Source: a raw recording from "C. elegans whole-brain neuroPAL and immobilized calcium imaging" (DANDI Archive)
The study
The recordings belong to a multi-lab collection used to ask how neuron positions vary between animals and whether neurons can be identified automatically in whole-brain images. NeuroPAL multicolour labels, imaged separately and not shown here, let some neurons be named.

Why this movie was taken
It is one of several recordings of spontaneous activity; no stimulus is logged. A young adult worm (strain OH16230, grown at 20 °C) is immobilized in a microfluidic chip, nose toward the right. GCaMP in neuronal nuclei is imaged by spinning-disk confocal: each spot is a nucleus, brighter when its calcium is higher. The single grey panel is a maximum projection of 12 planes 2.5 µm apart, so nuclei at different depths can overlap. There are 200 frames, about one volume a second, from 0 to 191.3 s; pixels are 0.321 µm (field about 160 by 77 µm). Neurons named at mid-clip (% from left, % from top): OLQVL (71, 48), OLQVR (72, 48), RMEV (61, 57). The clip is raw volumes 321-520 of 1500, selected using the authors' traces, cropped and smoothed, with fixed contrast and gamma 0.7. Motion and bleaching are uncorrected; the head can shift slightly. The picture may be rotated or mirrored.

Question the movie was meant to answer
Without a stimulus, does the calcium signal of individual head neurons change over time, and if so, in which nuclei, when, and how are changes in different nuclei related?

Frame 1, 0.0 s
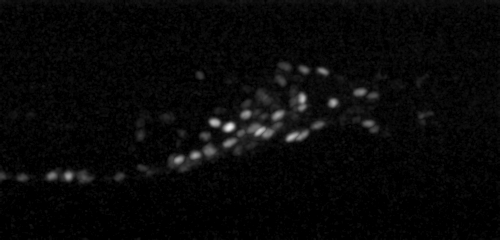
The head nervous system of this worm is a ring of ganglia around the pharynx, whose neurons signal mostly through graded voltage changes and calcium entry. GCaMP sits in their nuclei, so each spot reports one cell's calcium, smoothed over about a second or more, while the nerve ring, where they synapse, stays dark. Toward the nose, a few small groups of nuclei form the anterior ganglion. The place given for OLQVL and OLQVR lies just behind its lower pair and is almost dark, so the visible pair is probably not OLQ. RMEV matches the front member of a bright ventral pair. Because OLQV and RMEV are ventral cells and lie on the lower side, the single file of nuclei running toward the tail is probably the retrovesicular ganglion and ventral cord.

In other immobilized worms, interneurons and motor neurons switch together between states resembling forward and reverse commands, with faster head motor oscillations nested inside them (PMC7014571). The recording asks whether such spontaneous coordination appears here.

At the start, brightness is very uneven: two nuclei at the rear of the main cluster, a few ventral ones and some cord nuclei shine strongly, while many neighbours are barely visible. Some of the bright cells may be active, but reporter expression, depth and overlap also set brightness, so only later changes in each nucleus can reveal activity.

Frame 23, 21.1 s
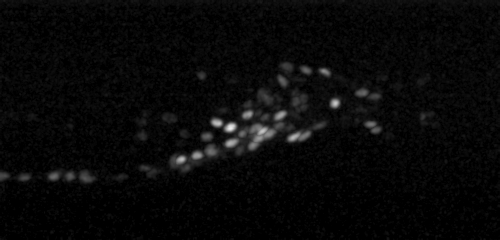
A few neurons in this unstimulated worm change activity in opposite directions while most of the network holds steady. In the upper, anterior part of the main cluster, the brightest nucleus loses half its calcium in about 6 s and nearly matches its dim neighbours by about 16 s, the one just below fading with it. A bright cord nucleus declines over the same 20 s, more slowly. The nucleus just in front of the ventral pair behaves differently: its calcium rises until about 7 s and only then fades.

Meanwhile, a nucleus on the ventral edge of the cluster emerges by about 7 s and climbs until about 17 s, an adjacent one joining from about 12 s. The isolated nucleus behind the anterior ganglion also brightens modestly. Opposed changes among steady neighbours rule out bleaching or a whole-head shift as the cause.

RMEV itself, the front cell of the ventral pair, keeps its calcium. RME cells are associated with forward movement and are opposed to the reversal neuron AVA (PMC13661047), so its steadiness argues against a forward-reverse switch here. The opposed group is more like the SMDD and SMDV head motor neurons, which alternate within the forward state even in immobilized worms (PMC7014571); without names this is a guess.

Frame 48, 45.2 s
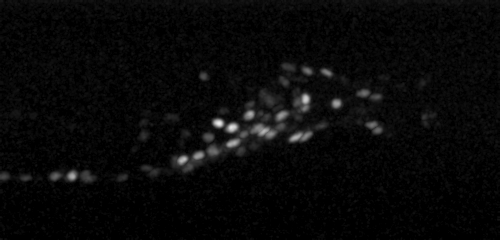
The opposed pattern now swings back, which supports a two-phase alternation better than a one-way drift. The ventral-edge nuclei lose calcium first: they peak until about 27 s, have clearly dimmed by 31 s and are barely visible by 45.2 s. The isolated nucleus behind the anterior ganglion also fades modestly. One cord nucleus, the one that declined over the first 20 s, switches on between 25.0 and 28.8 s and stays bright. In the upper anterior group, the silenced nucleus starts to rise at about 29–31 s, is strong by 37.5 s and stays high, with the one just below it rising more weakly.

The cord cell leads the anterior group by several seconds, so the neurons do not switch in lockstep. It could be a B-type motor neuron of the forward circuit, some of which oscillate in immobilized worms in loose coordination with head motor neurons (PMC7014571). Different calcium kinetics could also contribute.

RMEV and most of the bright nuclei again stay level, so the swing involves a small circuit rather than the whole network. The nucleus ahead of the ventral pair stays dim, so it is not tied to the anterior group.

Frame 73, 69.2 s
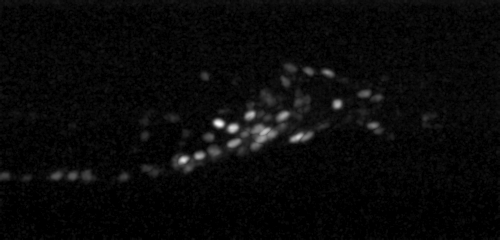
The head circuit has swung again, back to the phase of the first half-minute. The cord neuron that led the previous switch loses calcium first, gradually, from about 40 s. The strongest nucleus of the upper anterior group is still at its peak at 49 s, falls to half by about 56 s and nearly matches its neighbours by 65 s, its partner just below fading with it. The opposing ventral-edge nuclei start to rise at about 56 s, as the anterior cell passes half its height, and are strong by 65–69 s. Another cord nucleus, nearer the head, brightens from about 62 s.

The rise of one group overlaps the fall of the other, which fits reciprocal inhibition or a shared input of opposite sign. The cord cell again precedes the anterior group, although cell-specific calcium kinetics could contribute.

The nucleus ahead of the ventral pair brightens only transiently, peaking near 56 s as the anterior group falls. It therefore keeps its own phase and may receive partly separate input.

RMEV and the other strong nuclei still do not change. The alternation continues inside one steady background state, probably the forward-like one that RMEV activity suggests.

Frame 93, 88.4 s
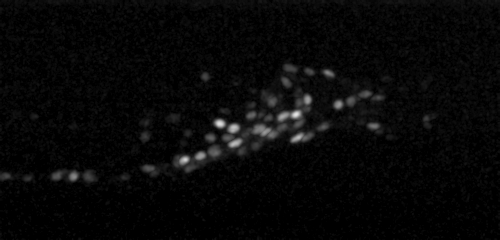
After one more ordinary head swing, the network abruptly begins to change its whole state. First the familiar order repeats: the leading cord neuron gains calcium between 72.1 and 75.9 s while the cord cell nearer the head fades, the ventral-edge nuclei decline through 81.7 s, and the strongest upper anterior nucleus rises by 81.7 s and is high by 85.6 s. The nucleus ahead of the ventral pair rises with it this time.

Then, from about 86.5 s, many more cells move together. A nucleus below the anterior group goes from near darkness to one of the brightest in about 2 s. Several others begin to rise, including one at the rear of the cluster, one just ahead of the isolated nucleus and one at the head end of the cord. A nucleus in the middle of the cluster loses about half its calcium, and the isolated nucleus, a dorsal one and RMEV start falling.

Many neighbours keep both place and brightness, so a depth shift is an unlikely cause. Falling RMEV suggests that the forward-like state is ending. The abrupt riser could be AVA, a reversal command neuron that is opposed to RME in other worms (PMC13661047), but it is unnamed here.

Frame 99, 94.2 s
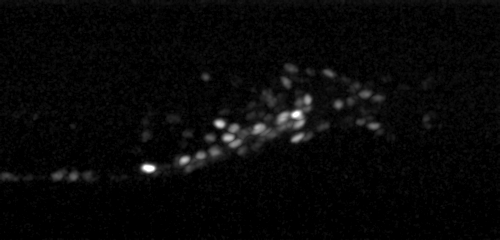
The network is now crossing from one global state to another, the largest coordinated change so far. In about 6 s one population shuts down: RMEV loses roughly another third of its calcium, and the isolated nucleus, a dorsal-row nucleus, a mid-cluster nucleus, one of the bright rear nuclei and several cord cells, including the earlier leader, fall with it. A second population takes over. The nucleus below the anterior group reaches its plateau by about 90 s, its neighbours and a rear nucleus by about 93 s, and a cell at the head end of the cord climbs steadily until it nearly matches the brightest.

RME activity belongs to forward states and AVA to backward ones (PMC13661047), so this looks like a forward-to-reverse command switch, though the worm cannot move. The cells differ in speed: the fastest is probably close to the command neurons, the slower ones may integrate its output.

The nucleus just ahead of the isolated one behaves differently, peaking near 89 s and fading again, so it marks the transition rather than the new state. From about 92 s, dim anterior ganglion nuclei begin to emerge dorsally and at the OLQV position. The strongest upper anterior nucleus dips near 90 s and recovers, so the head oscillator is disturbed but not stopped.

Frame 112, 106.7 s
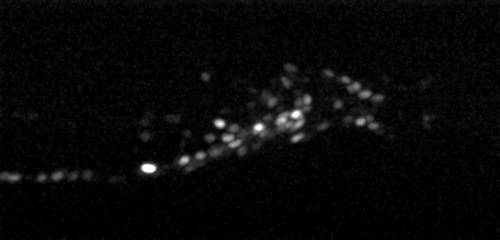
The network settles into its new state, and slower members are still being recruited. RMEV falls to about a quarter of its earlier level, and the isolated nucleus and the suppressed mid-cluster cells stay low. The nucleus below the anterior group and the cell at the head end of the cord remain very bright. A mid-cluster nucleus climbs over about ten seconds to a plateau near 104 s, so it joins by slow summation rather than a sudden jump.

The ventral cord changes over as well: two nuclei farther tailward brighten while the former leader and its neighbours fade away, each in place. This is what an exchange between forward (B-type) and reverse (A-type) motor neurons would look like, although these cells are unnamed.

Dorsal and ventral anterior ganglion nuclei brighten together, half-way by about 97–99 s, while adjacent cells hold steady. The ventral one lies at the position given for OLQVL and OLQVR, so OLQ involvement is likely; the dorsal identities are a guess.

The strongest upper anterior nucleus peaks near 100 s and then loses calcium, while the one ahead of the ventral pair begins to rise, as near 53 s. The ventral-edge pair has barely moved. The faster head rhythm is therefore still present, but its opposing phase is weak.

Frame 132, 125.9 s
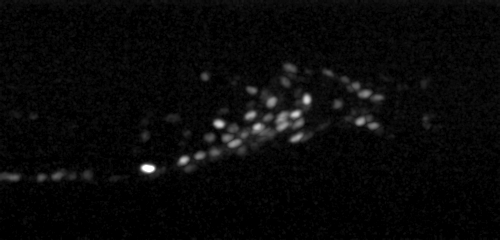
The network holds its new state until about 118 s, then begins a partial return toward the earlier one. Until then the strongest upper anterior nucleus only sags, to about half its peak near 111 s, while the nucleus ahead of the ventral pair peaks and the ventral-edge cells rise slightly. The anterior nucleus recovers from about 114 s and is fully high by 121 s.

The wider change follows. From about 119–121 s many of the cells that switched on near 90 s lose calcium together: the nucleus below the anterior group, its neighbours, the mid-cluster and rear nuclei, both tailward cord cells, and the dorsal and ventral anterior ganglion nuclei, including the one at the OLQV position. Their common fall strengthens their assignment to one population. The mid-cluster nucleus silenced near 90 s comes back strongly, and RMEV starts a small recovery. Such a swap in both directions cannot be bleaching and is hard to explain by movement.

A dorsal nucleus farther back, dim until now, also switches on from about 118 s. The cell at the head end of the cord stays near the display maximum, so only a large fall would show. The reverse-like state seems to be losing its hold, perhaps because the forward circuit is briefly released from inhibition.

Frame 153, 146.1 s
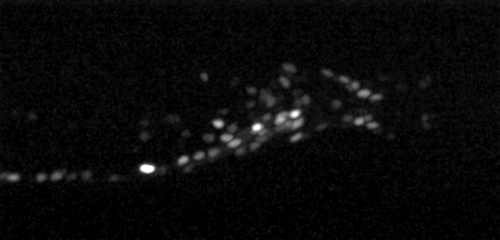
The return toward the earlier state fails, and the network goes back to the reverse-like one. The forward-like cells reach only a brief peak at about 128–132 s: the mid-cluster nucleus regains its full earlier brightness, but RMEV, the isolated nucleus and the dorsal-row nucleus regain about half or less. Their opponents reach their low at about 130–133 s, including the nucleus below the anterior group, the rear nucleus, the cord pair and the anterior ganglion cells. By 140 s most of these have recovered and the forward-like cells are fading again.

This incomplete swap suggests two competing populations, with the second staying strong enough to recapture the network. The nucleus just ahead of the isolated one gives a small, brief rise near 135 s, as it did more strongly at the first entry near 89 s, so it may signal entry into this state.

The strongest upper anterior nucleus falls too, starting near 130 s and declining gradually to a third of its peak by about 144 s. The ventral-edge nuclei re-emerge from about 138–142 s. The head alternation thus continues alongside the global state. The cell at the head end of the cord shows at most a slight dip, so it largely rode through the excursion.

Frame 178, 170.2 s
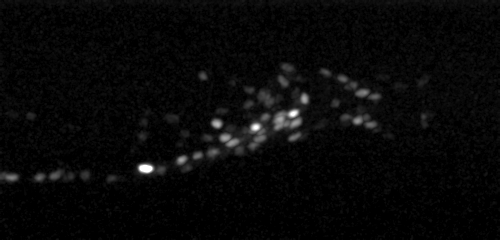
The global state holds firm for this interval while the head circuit completes another swing within it. RMEV, the isolated nucleus and the other forward-like cells stay low, while the nucleus below the anterior group, the mid-cluster nucleus, the cell at the head end of the cord and the tailward cord cells stay high. The worm's reverse-like network state therefore does not need to be retriggered each time the faster cells alternate.

Within it, the ventral-edge pair gains calcium after 146.1 s, is strongest at about 156–167 s and has clearly weakened by 170.2 s. The strongest upper anterior nucleus stays low until about 165 s, then rises steeply and is bright by 170.2 s. The opposed timing seen in the first minute persists after the global switch, which fits a head motor oscillator that runs inside either command state, although in other worms reversal alters SMD activity and lowers its frequency (PMC7014571).

A nucleus in the cluster below the anterior group brightens with the anterior cell near 170 s; it is not the one that switched on near 88 s. The former cord leader stays silent, so it is not required for this swing. One rear nucleus, falling since the switch, continues to fade slowly.

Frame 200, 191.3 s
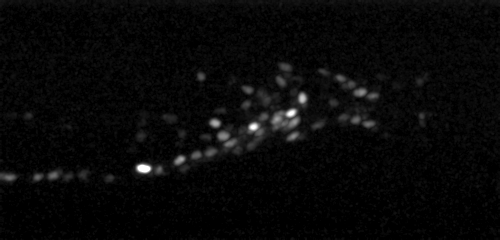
The head circuit makes one short extra cycle while the reverse-like global state continues. The strongest upper anterior nucleus loses calcium from about 173 s, bottoms near 183 s well above its earlier silences, recovers by 187.5 s and is high at 191.3 s. The ventral-edge nucleus does the reverse, standing out at about 181–183 s and almost gone by 191.3 s. Two peaks less than 20 s apart show that the alternation has no fixed period; mutual inhibition with variable drive could produce this.

A dorsal nucleus farther back brightens from about 184 s, together with the anterior cell, as it did near 120 s. The cell ahead of the ventral pair emerges by 181–183 s as the anterior cell falls, as it did near 53 s, but stays visible through the recovery, consistent with partly separate input.

RMEV and the other forward-like cells remain low. The nucleus below the anterior group and the cell at the head end of the cord stay bright, so there is no sign of a switch back. The nucleus at the OLQV position and its dorsal counterpart have lost part of their calcium since about 155 s, so members of the active set adapt at different rates even though the state persists.

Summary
The worm's head neurons form a recurrent network that changes state without a logged stimulus; nuclear GCaMP reports each cell's calcium with some lag. Two kinds of change are layered. The larger is a network-wide switch at about 87–100 s. RMEV, the isolated nucleus behind the anterior ganglion, dorsal-row and mid-cluster nuclei and several cord cells lose calcium. A nucleus below the anterior group, its neighbours, rear and mid-cluster nuclei, a cell at the head end of the cord, other cord cells, and dorsal and ventral anterior ganglion nuclei, including the OLQV position, gain it. At about 119–135 s many of them swap part-way back, then the new state returns and lasts to the end. Since RME belongs to forward states and AVA to backward ones (PMC13661047), this looks like a forward-to-reverse command switch, but no behaviour is reported.

The second is a faster alternation of a few head neurons. The strongest upper anterior nucleus is high at 0 s, at about 37–52 s, over much of 84–130 s with dips near 91 and 111 s, near 172 s and at 190 s. Ventral-edge nuclei oppose it, at about 10–30, 60–80, 145–167 and 182 s. This resembles the SMD head oscillator nested in command states (PMC7014571); the cells are not named.

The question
Yes: individual nuclei change spontaneously, at different times, while many neighbours hold steady in place and brightness. At least a dozen nuclei fall and a dozen rise in the switch, the fastest in about 2 s, the anterior ganglion and tailward cord cells over 10–20 s. RMEV is high until about 85 s, low from about 100 s and partly restored only near 131 s. The anterior and ventral-edge cells are anticorrelated before the switch (r about −0.9) and after it (about −0.8). A cord cell leads the swings near 28, 49 and 75 s, then is silenced by the switch. The movie answers the question well for timing and opposition; most identities and all causal connections remain open.

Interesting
1. The cell at the head end of the cord switches on at 88–94 s and stays near the display maximum for about 100 s, with at most a slight dip during the partial return. It could have a persistent active state or the strongest reverse-like drive. I am confident of the rise; modest falls would be hidden by saturation. Unsaturated traces, NeuroPAL naming and silencing its inputs would test it.

2. The nucleus just ahead of the isolated one pulses near 89 s and, weakly, near 135 s, each time as the reverse-like set takes over. It could signal the transition itself. Confidence is low to moderate with one strong and one small event. Comparing it with every transition in all 1500 volumes, then ablating it, would test it.

3. The head alternation survives the switch but is biased for a time: the ventral-edge cells stay low from about 87 to 140 s, although the anterior cell dips twice. The command state may favour one phase of the oscillator. Confidence is moderate, since nuclei overlap in projection. Unprojected, named SMD traces across many switches, with AVA silenced, would test it.

